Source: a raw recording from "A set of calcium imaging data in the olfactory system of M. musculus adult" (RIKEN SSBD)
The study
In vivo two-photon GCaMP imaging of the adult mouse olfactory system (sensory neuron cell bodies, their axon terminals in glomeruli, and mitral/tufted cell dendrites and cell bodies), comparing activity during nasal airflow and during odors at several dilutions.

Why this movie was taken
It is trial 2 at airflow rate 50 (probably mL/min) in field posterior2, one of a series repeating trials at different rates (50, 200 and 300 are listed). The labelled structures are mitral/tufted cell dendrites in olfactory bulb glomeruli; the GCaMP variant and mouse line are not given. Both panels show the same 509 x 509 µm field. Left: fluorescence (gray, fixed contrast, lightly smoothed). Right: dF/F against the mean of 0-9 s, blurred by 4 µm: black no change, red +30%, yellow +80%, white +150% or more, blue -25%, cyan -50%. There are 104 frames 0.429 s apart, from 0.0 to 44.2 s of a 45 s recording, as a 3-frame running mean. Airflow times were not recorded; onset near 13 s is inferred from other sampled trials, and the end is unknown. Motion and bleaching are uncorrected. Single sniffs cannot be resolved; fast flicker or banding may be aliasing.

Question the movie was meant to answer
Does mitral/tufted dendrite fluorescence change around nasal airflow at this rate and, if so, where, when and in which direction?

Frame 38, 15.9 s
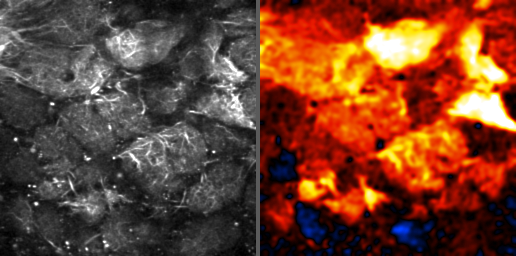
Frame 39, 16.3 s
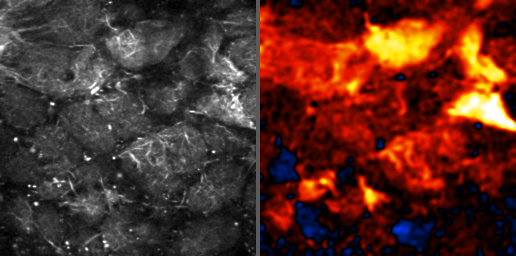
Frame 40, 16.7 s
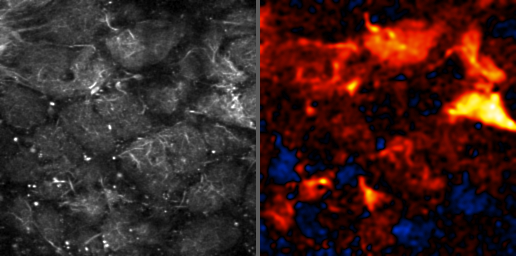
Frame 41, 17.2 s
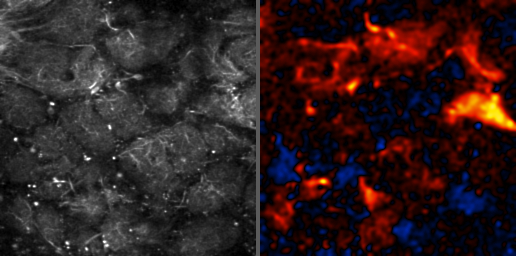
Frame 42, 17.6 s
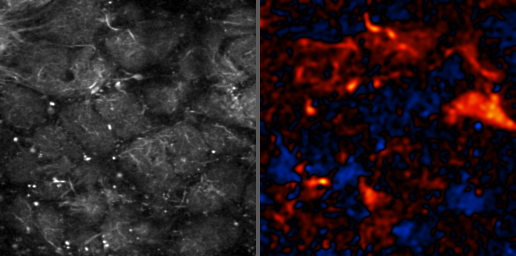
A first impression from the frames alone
One glomerulus is suppressed during the surge, ramps up during presumed airflow, then steps up at the presumed end. Frames: this territory dips by about 8% while its neighbours surge. It climbs from about 17 s to a plateau near 35%, steps from about 23.2 s to about 95% at 24.9 s, then takes about 10 s to decay. The notes report the same sequence in the other trials at this rate, whereas at 200 and 300 it stays below its mean until the same moment. Inference: the output neurons of one glomerulus report both the waning of excitation elsewhere and flow offset. Release from lateral inhibition, a receptor type quieted by flow, or a response to falling pressure could each produce this. The slow final decay argues for lingering input, because tufts in this field can clear calcium much faster.

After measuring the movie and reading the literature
One glomerulus brightens most when nasal airflow stops
In a mouse's olfactory bulb, one small cluster of output-neuron branches dims slightly after air starts moving through the nose, partly brightens during weak flow but stays dim during strong flow, and flares most at about the moment the flow seems to stop.

What is missing comes first: there is no valve record, no no-flow trial and no change of flow duration, so 'flow stop' near 23 s is inferred from neighbours falling then at rates 200 and 300. The data are one field, with single trials opened at those rates.

Most glomeruli in this field light up when air starts through the nose. One compact glomerulus at lower left does nearly the opposite. At rate 50 it gives a small blip, dips (about -6% in the colour panel), climbs as the neighbours' surge dies, sits near +33%, then jumps from about 23.3 s to about +85% and fades over some 10 s. All four rate-50 trials agree. At 200 and 300 it stays below baseline throughout presumed flow and rises only at the end. The step is in six of six movies, and the complete pattern is confined to one glomerulus: 10 contiguous tiles of 1,024. Motion, surrounding light and the running mean cannot produce it. The dip's true size is uncertain.

The first reading needs trimming. Three other regions also step up at rate 50, though they respond at onset too. And the step comes 0.4-0.8 s later at higher rates, one or two frames.

Mechanism is only partly constrained. Suppression lasts as long as activity elsewhere: briefly at 50, throughout at 200 and 300. That fits inhibition scaled by bulb activity, masking a slow drive. But several results go against release from neighbours as the whole story. At rate 50 the step has no matching fall: about 1% of pixels drift down then, no more than at other times. The lag at higher rates is shared by two OFF territories and absent in three, so it is not a clean signature of gating. Correlation with field fluctuations is inconsistent (-0.22 to -0.91). Something at offset must itself add drive or remove inhibition from outside the field. Simple rebound is unlikely, since longer suppression gave smaller peaks. Mechanosensory drive, residual odour, CO2 or a contaminant all remain open.

The likely source paper (Iwata et al. 2017) could not be found in the open collection, and a 2017 airflow-pattern study was closed. The nearest paper opened, PMC13066794, reports odour OFF responses in mitral/tufted glomeruli, including rebound after suppression. This is a new example of that kind, with airflow in place of odour. What I did not find in print is the rate dependence: escape from suppression at low flow, suppression throughout at high flow, and a shrinking offset peak.

Decisive tests: vary airflow duration with logged valve times; image sensory terminals in the same glomerulus; block GABA receptors.

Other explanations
(1) Purely sensory origin (about 28%): receptors quieted by flow and driven when flow stops (residual or endogenous odour, CO2, pressure change). For: several territories step together, the slow decay, the rate-50 step without neighbour fall; PMC8059884 reports that odour-evoked MT suppression usually goes with reduced glutamate input. Against: does not by itself predict the step's lag behind neighbours' decay, which is only 1-2 frames. Untested without terminal imaging.
(2) Trace odour in the air line reaching a sensitive glomerulus, more strongly inhibited at higher flow (about 15%). For: the slow ramp at 50 only. Against: the sharp step at presumed stop also needs release or trapping. Not excluded.
(3) Simple post-inhibitory rebound (about 5%). Against: peak shrinks as suppression lengthens, and at 50 the step starts from well above baseline.
(4) A fixed-clock event, e.g. valve sound or arousal, rather than flow stop (about 5%): flow duration never varies here, so not excluded, though neighbours' activity ends then at 200/300.
(5) Motion, focus, neuropil, averaging or display artefact (<2%): negligible shifts, ring subtraction, 6/6 repeats. The running mean blurs edges by about one frame and cannot make a 100-point step or a 5 s plateau.

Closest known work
NEAREST OPENED: PMC13066794: mouse MT glomerular dendrites show odour OFF responses anticorrelated with ON, including rebound after suppression, with release of inhibition proposed. Same: compartment, sign, seconds-long persistence. Differs: odours in awake mice in a constant airstream. Left as new, within what I could open: an OFF glomerulus for airflow itself, with a ramp at low flow only and an OFF peak that shrinks with rate.
PMC3578271 (opened): juxtaglomerular OFF cells tracked odour duration; inhibited cells sometimes rebounded. Differs: cell type, odour.
PMC8059884 (opened): odour-evoked MT suppression usually mirrors reduced glutamate input. Supports the sensory rival.
PMC11908152 (opened): more excitation brings more suppression in subsets of MT glomeruli. Differs: odour concentration, not flow.
PMC3027679 (opened): nasal flow rate reshapes rat bulb responses; passages read give no OFF response.
PMC12506969 (opened): airflow discrimination and inhibition; no OFF glomerulus in passages read.
PMC13116878 (opened): airflow drives activity in a glomerulus-specific way; cites earlier airflow maps.
PMC6596515 (Wu 2017, airflow patterns in the bulb): tried, not open, so a prior airflow-OFF report is possible.

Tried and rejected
Motion or focus: rejected. Neuropil bleed: timing, plateau and step survive ring subtraction. Simple rebound: peak falls with longer suppression. Release from imaged neighbours as sole cause of the rate-50 step: rejected, since falls then are small and smooth. My earlier 'no territory falls at 23 s' was too strong: 15 small regions fall about 10%, comparable to other windows. My earlier 'left-edge OFF territories show no rate delay' was selective: two of the OFF territories are delayed. 'Only one glomerulus' steps: rejected. Gray-panel percentages as true dF/F: rejected.

